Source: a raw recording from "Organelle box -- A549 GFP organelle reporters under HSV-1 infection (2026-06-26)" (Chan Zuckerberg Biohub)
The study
Live A549 human lung adenocarcinoma cells, each well carrying one GFP-tagged organelle marker (NPM1, H2BC21, SLC3A2, ACTB, G3BP1 or CLTA), are left uninfected or given mCherry-tagged herpes simplex virus 1 (HSV-1) at MOI 3, and imaged on a spinning-disk confocal.

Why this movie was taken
It is one of many fields collected for the archive, not chosen for what it shows, and may be uneventful. This is infected well C6 with the CLTA marker; 32 infected fields (wells B6, C6) and 9 uninfected fields (A6) were filmed with it. Four panels of one field: top left, GFP-CLTA (clathrin-coated vesicles), a maximum projection that may not span the cells' whole depth; top right, label-free phase; bottom left, the virus's mCherry, which fills infected cells; bottom right, Hoechst (DNA). The last three are single planes. Seven frames, at 0, 3, 6, 9, 12, 15 and 18 h after virus was added; cells can move, divide or detach unseen between them. 0.352 µm per pixel. Fluorescence has fixed contrast and gamma 0.7; the brightest parts can saturate. No correction for bleaching, drift or focus. Fields of one well may overlap.

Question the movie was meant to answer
Do the clathrin marker, cell shape, viral mCherry and DNA stain change over 18 h after virus is added, and if so when and in which cells?

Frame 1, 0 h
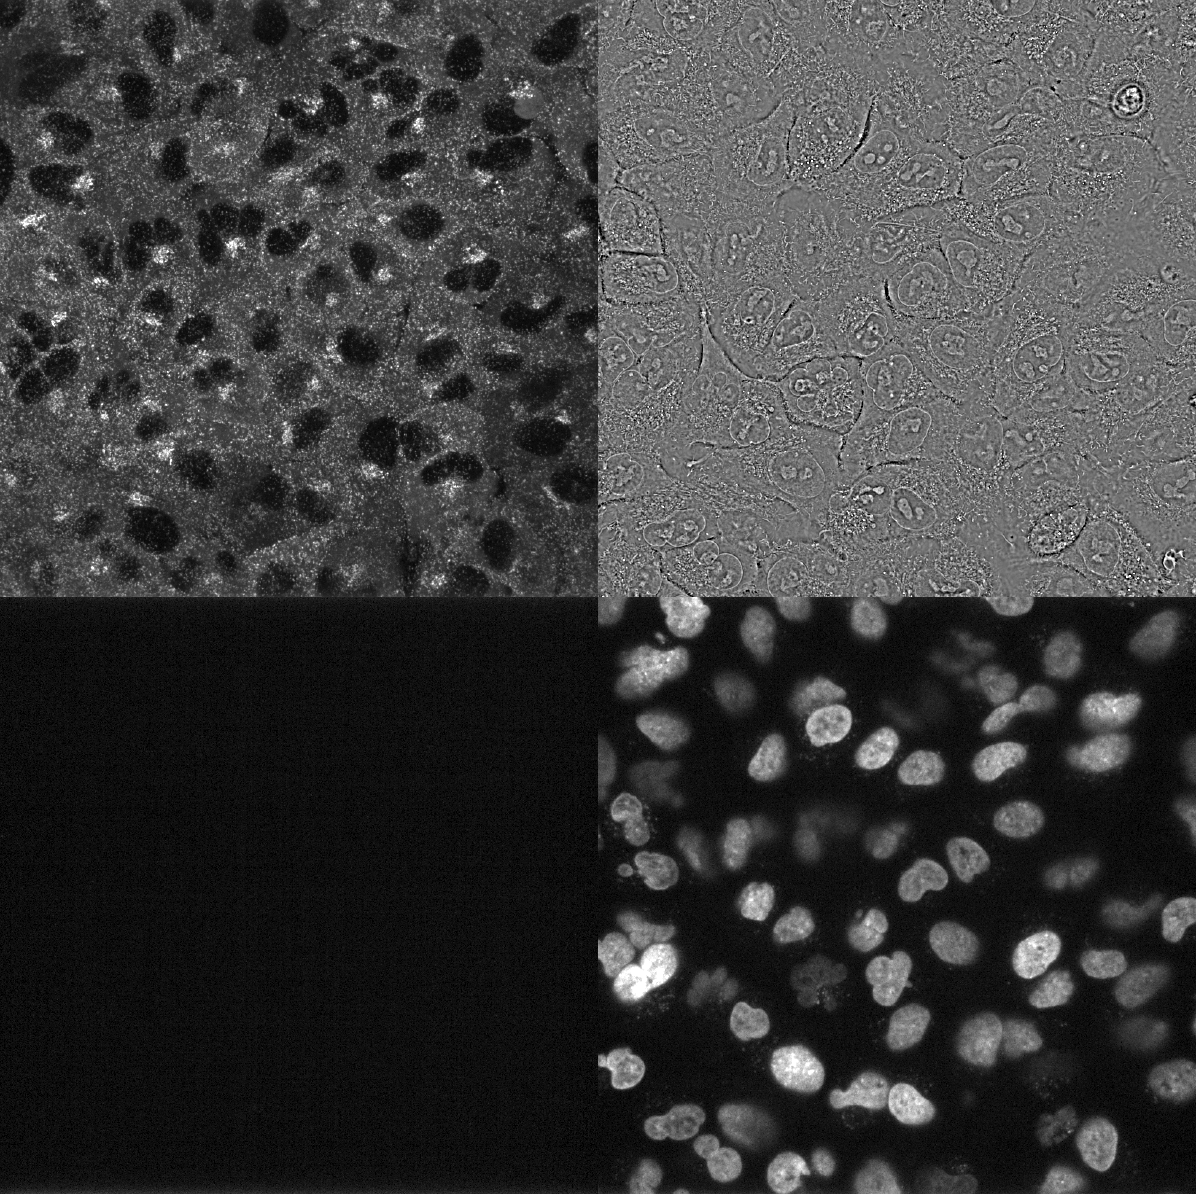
These A549 cells form a crowded epithelial sheet in which clathrin sorts membrane cargo. Clathrin light chain (GFP-CLTA) shows as fine puncta throughout the cytoplasm, probably pits and vesicles at the plasma membrane and on endosomes, and as a brighter cluster beside many nuclei, where the trans-Golgi network and recycling endosomes normally lie. A diffuse cytosolic pool fills the space between them and leaves the nuclei dark.

HSV-1 will test this system from the nucleus outward. In other work its capsids travel along microtubules to nuclear pores and inject DNA; viral genes are then expressed in sequence, replication compartments displace host chromatin, and new virions acquire their envelopes from trans-Golgi or endosomal membranes, the compartments clathrin serves.

At 0 h no cell shows mCherry above background, as expected before viral gene expression, so this frame cannot tell which cells virus has reached. The cells are spread and tightly apposed, with clear nuclear outlines and prominent nucleoli; only an occasional rounded, refractile body stands out. Chromatin fills the nuclei with fine texture. Many nuclei are lobed or accompanied by small nuclear fragments. Uninfected, sparser wells of the same line have mostly smooth oval nuclei at this time, so the aneuploidy of this cancer line is not a sufficient explanation; crowding or the history of this well may contribute. Irregular nuclei alone will not indicate infection. The dimmest nuclei probably lie partly outside the single Hoechst plane.

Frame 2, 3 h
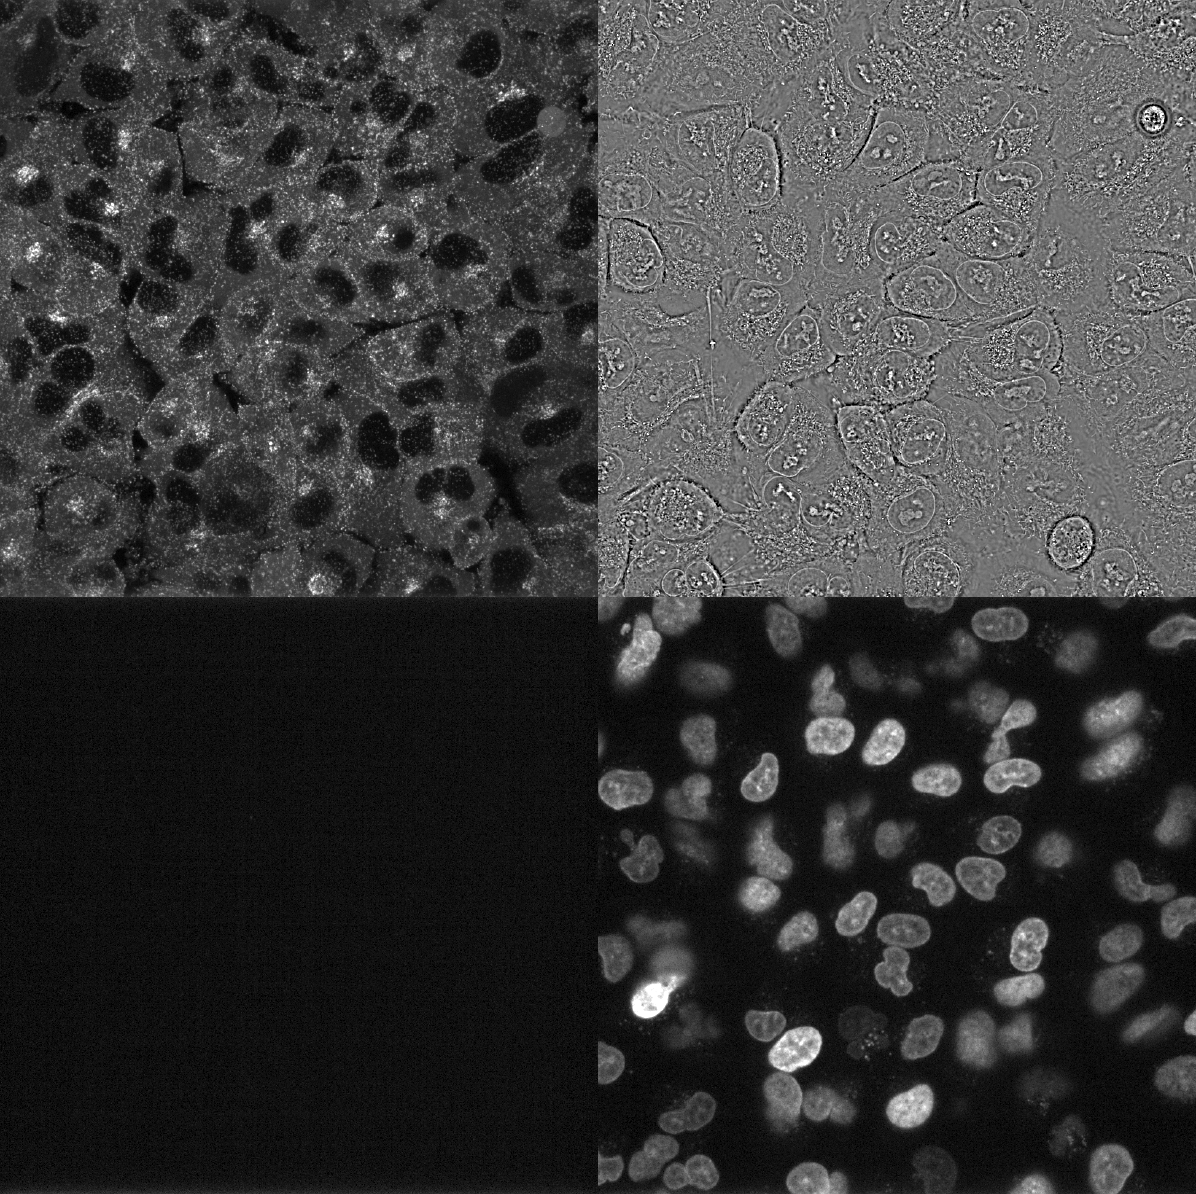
The epithelial sheet is only starting to loosen, before any cell makes detectable viral mCherry. Narrow dark slits, about 1% of the field, now separate neighbours that were tightly apposed at 0 h, and more cells have thick, refractile edges, some still tethered by thin fibres. The cells have probably shortened by actomyosin contraction and weakened adhesion. Early infection could cause this, but so could handling. Cells in sparser uninfected wells stay mostly flat over these three hours, yet gaps widened in one of three such fields, so the cause is still open.

Clathrin still marks juxtanuclear clusters, so the trans-Golgi/endosomal region appears largely intact. Peripheral puncta are slightly sparser, but they thin out similarly in uninfected cells, so this is no sign of infection.

Many nuclei now show a sharper chromatin rim and coarser internal foci. Hoechst at the rim rises from about 0.7 to 0.9 of that in the core, while uninfected nuclei stay near 0.7, which fits early chromatin reorganisation; nuclei lifted through the focal plane by thickening cells could contribute. One cell has rounded up over a faint, uneven nucleus, without visible mitotic chromosomes. Absent mCherry does not exclude infection: at 3 h, reporter protein may not yet have accumulated.

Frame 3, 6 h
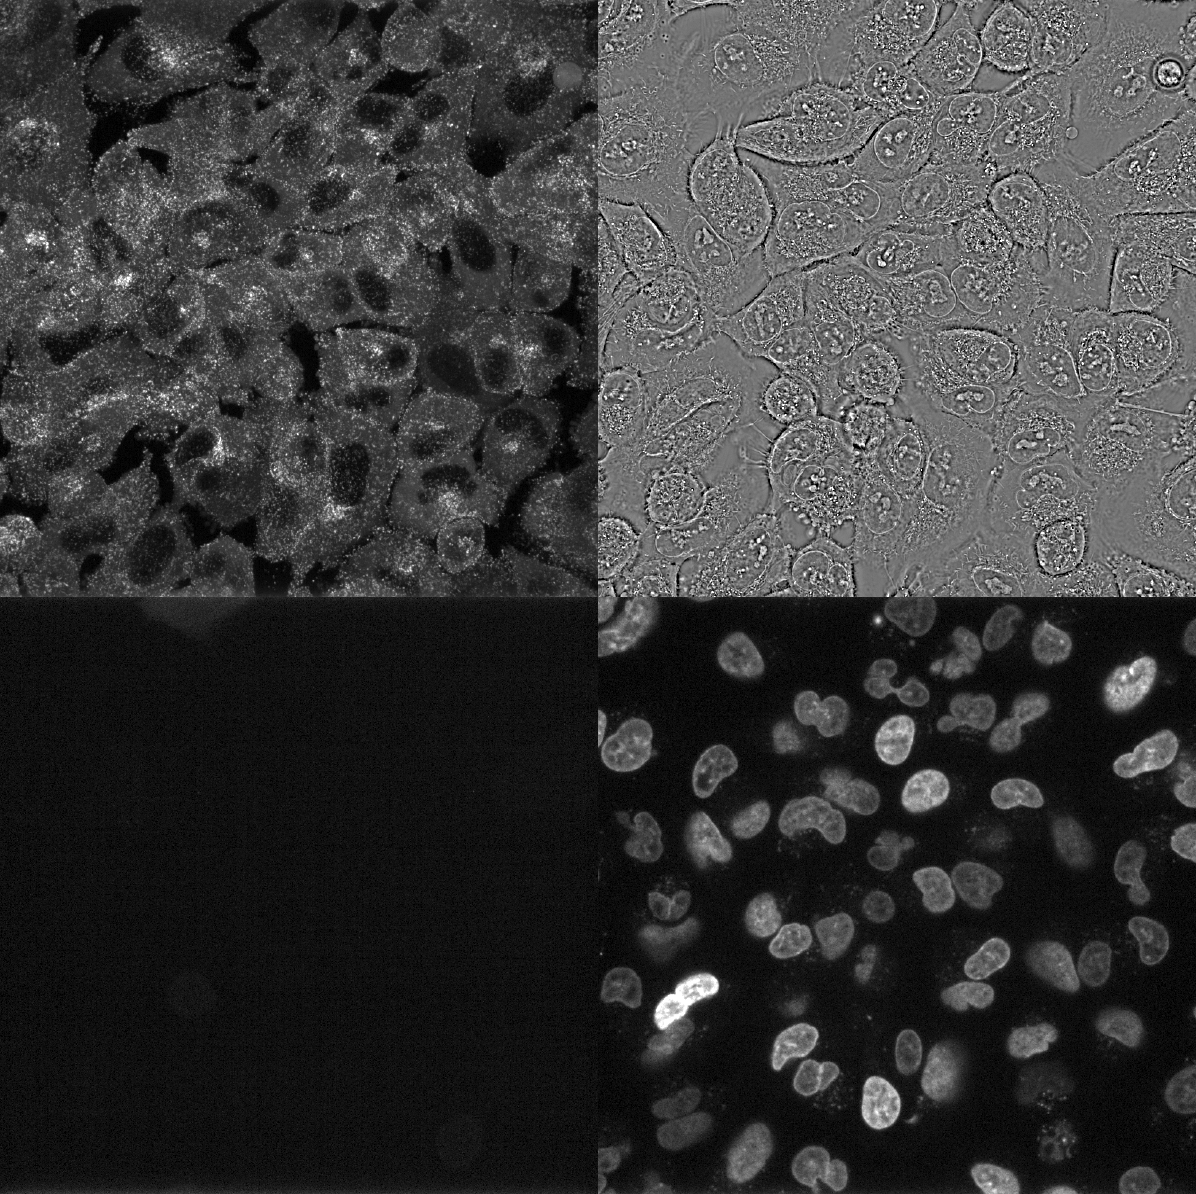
The first cells are now making detectable viral protein: mCherry rises clearly in a spread cell at the field's upper edge and, about four times more faintly, in two rounded cells. A broad cell at the right edge is probably just emerging from background too. Viral gene expression has crossed the detection threshold there first, perhaps because those cells received more genomes or began transcription sooner. Other equally rounded cells show no signal, so rounding alone does not produce it, although autofluorescence of dying cells remains possible. One positive round cell was already round at 3 h with an uneven nucleus; staying round for hours argues against ordinary mitosis.

The sheet keeps loosening. Bare gaps grow to about 5% of the field, and more cells are compact and refractile, some trailing retraction fibres. Uninfected cells instead spread into their gaps over this interval, and some are dividing, so the loosening belongs to the infected well. Because it reaches far beyond mCherry-positive cells, it probably reflects infection still below detection, or signals from infected neighbours.

Compact juxtanuclear clathrin clusters become fewer and puncta more scattered, suggesting uneven endosomal/trans-Golgi dispersal, although thickening cells complicate this projection.

Chromatin is also shifting ahead of the reporter. About a quarter of measured nuclei in mCherry-negative cells now have more DNA at the rim than in the core, which was not found in uninfected nuclei. Most nuclei still lack wholesale chromatin displacement.

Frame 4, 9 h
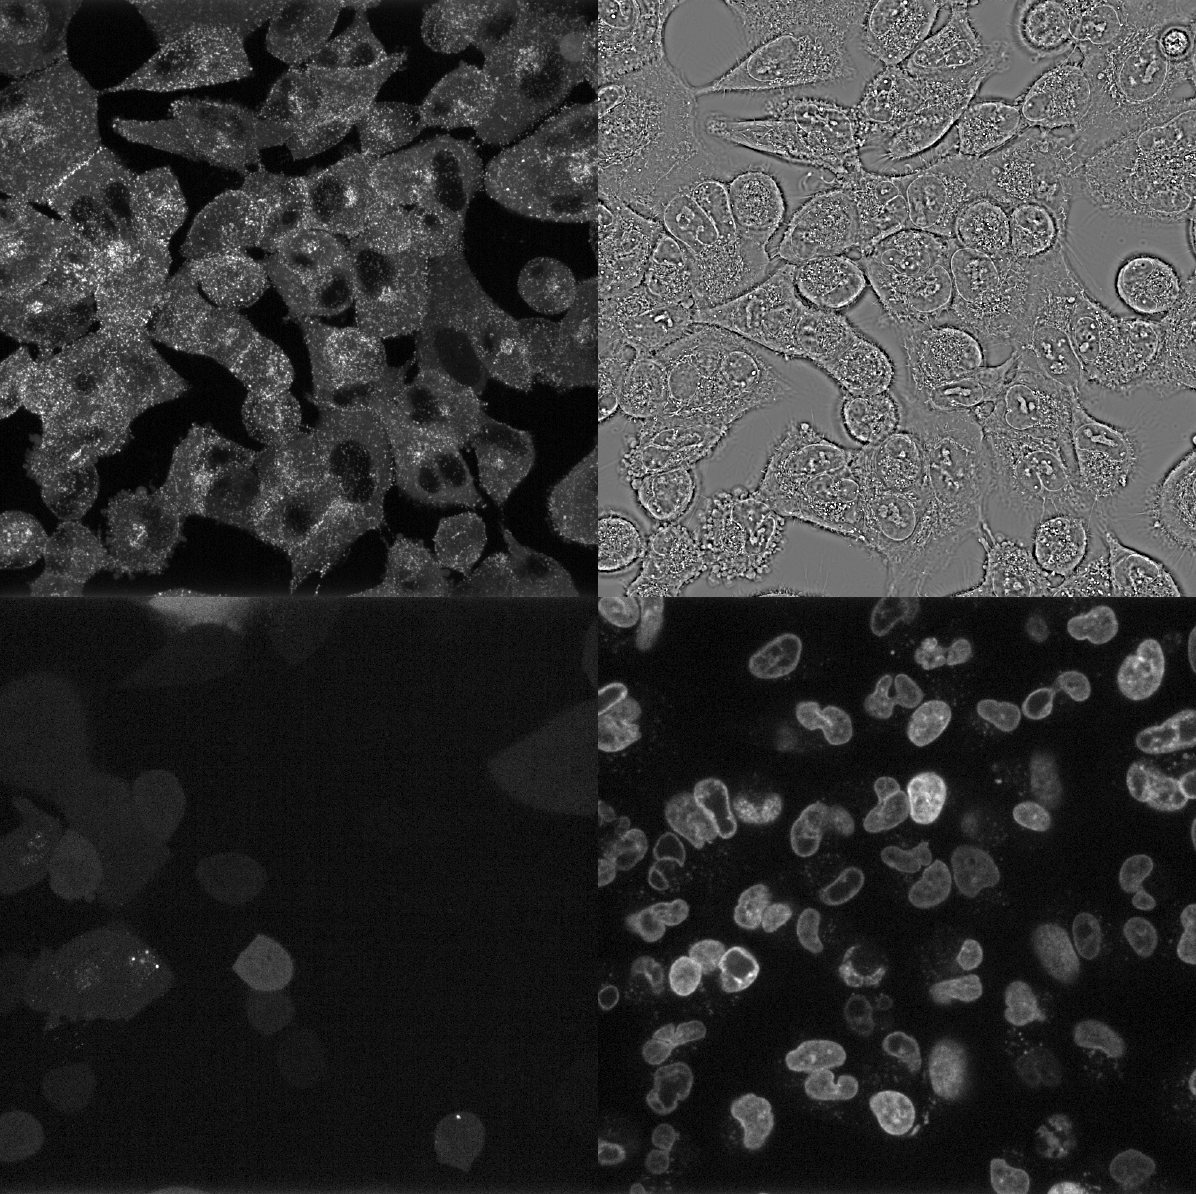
Infection has become overt in a subset of cells, with viral gene expression and nuclear takeover now visible together. The cell at the upper edge makes much more mCherry, and at least a dozen others have crossed detection unevenly, as expected if they differ in genome number or start time. The lower rounded cell that was faint at 6 h is now clearer, favouring true signal over autofluorescence.

Several mCherry-positive cells now have hollow nuclei, their DNA pressed into a bright rim or crescent; the strongly positive cell mid-sheet is a clear example. Growing viral replication compartments probably displace host chromatin. One hollow nucleus lies in a cell without visible mCherry, so the reporter may lag.

The sheet has split into islands, yet some fully rounded cells and a blebbing one lack clear mCherry, so rounding alone does not mark infection. Clathrin puncta persist in positive cells, often scattered, suggesting reorganised rather than lost endosomal/trans-Golgi membranes. Bright mCherry spots in a few cells could be viral assemblies or lysosomes.

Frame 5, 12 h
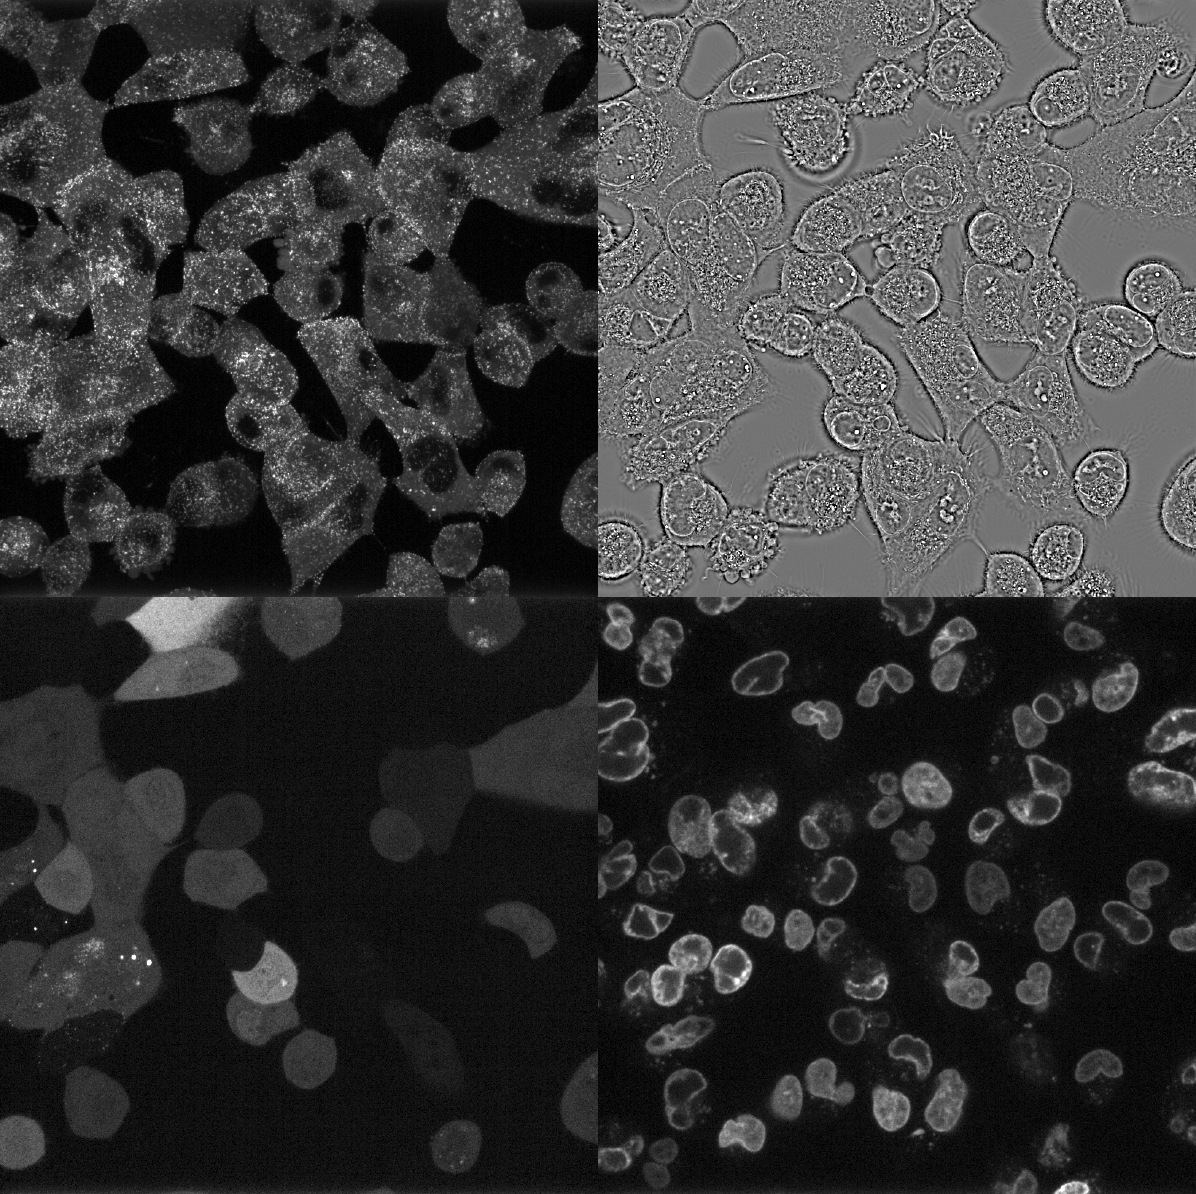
Viral gene expression is both strengthening and recruiting more cells. The upper-edge cell is now by far the richest in mCherry, its spindle-shaped neighbour has risen sharply, and weaker cells span the field. This staggered rise within three hours fits single-round infection progressing at different rates, probably with some cells infected later.

Nuclear takeover is following: many mCherry-positive cells, including several newly detectable ones, have DNA confined to a rim or crescent, as expanding replication compartments would cause. The match is imperfect, since a small ring-like nucleus persists in a cell near the upper right without clear mCherry.

Positive cells are often rounded, but several remain broad and spread. Two blebbing cells lack clear mCherry, while spread cells low in the middle of the field, also negative, keep prominent nucleoli and filled nuclei, so they may be uninfected or early.

Clathrin persists as abundant scattered puncta in most positive cells; in the brightest, they look sparse over a diffuse pool, perhaps reflecting less assembled clathrin or its flat shape.

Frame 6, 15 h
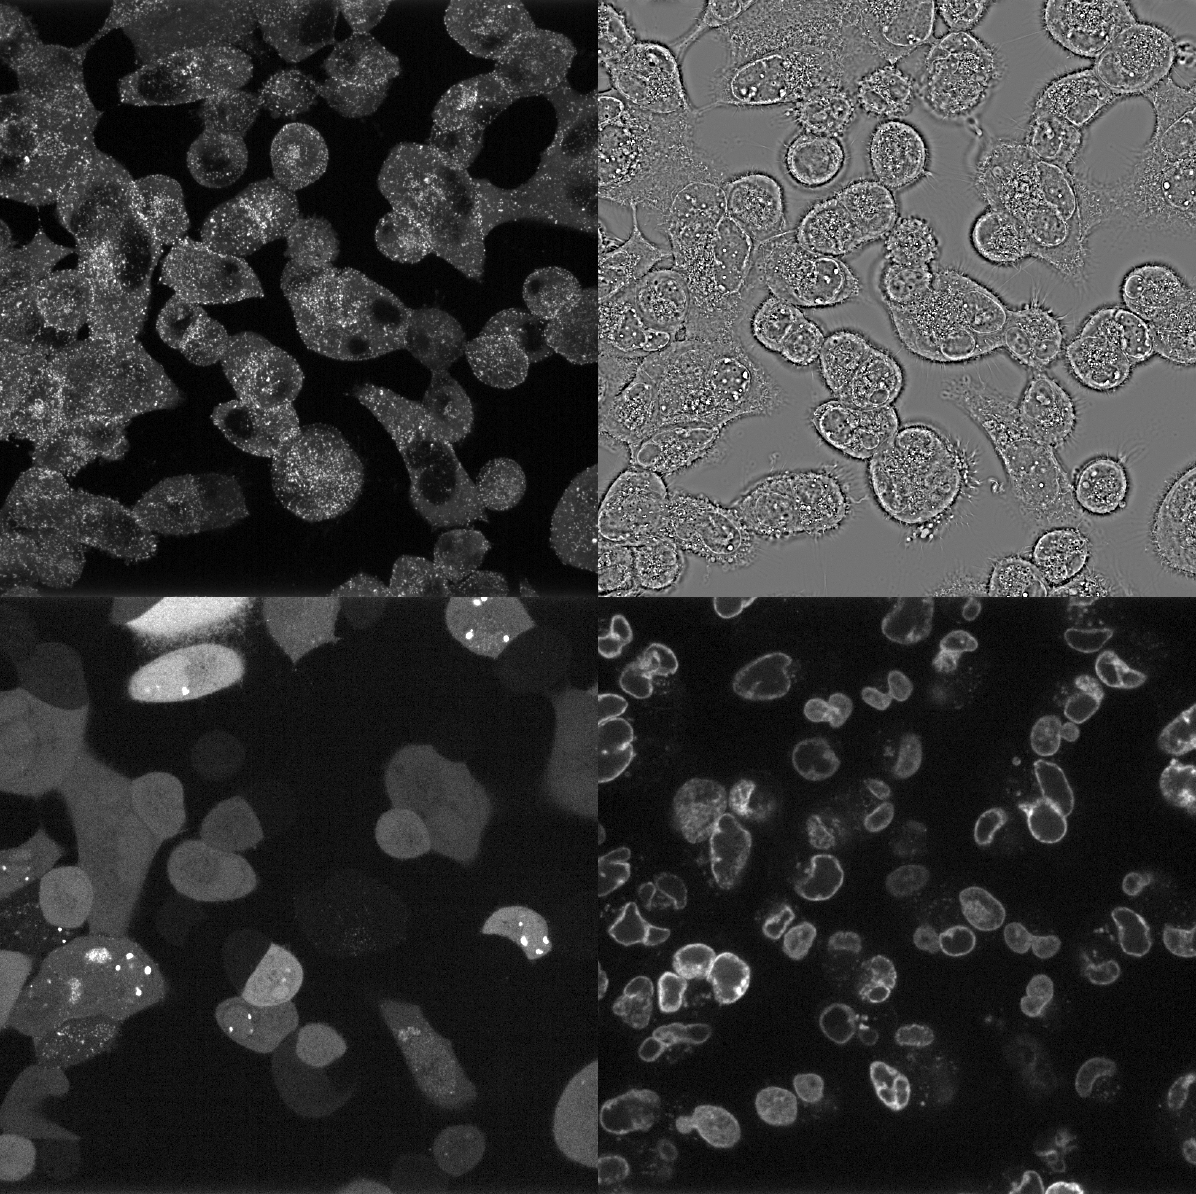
Infection is now reaching cells that had seemed spared, and those cells are letting go of their substrate. The spread pair low in the middle, mCherry-negative at 12 h, has drawn up into a rounded group with retraction fibres, together with the small rounded positive cell that already lay on it. The group has a single outline in phase, but mCherry separates it: the small cell is bright, a larger one is about five times dimmer and newly positive, and a third region beside it stays nearly dark. The nucleus in the newly positive part is hollow and partitioned, so "early" fits better than "uninfected". A bulky cell or cluster mid-sheet with at least two nuclei has likewise become faintly positive. Two adjoining cells could look the same, so fusion is unproven.

Cells infected earlier keep accumulating viral product: the upper-edge cell is still brightening and its neighbour has more than doubled. Large mCherry spots have appeared or enlarged in several positive cells, including the crescent-shaped one. Lysosomes are plausible, since mCherry resists acid and proteases, but viral assemblies remain possible.

The elongated cell lower right stays spread while its mCherry rises about sixfold. It has lost the prominent nucleoli it showed at 12 h, and its first mCherry spots cluster beside the nucleus. A newly rounded cell above mid-sheet still lacks mCherry. Clathrin puncta persist, densely even over the rounded group, so rounding does not require their loss.

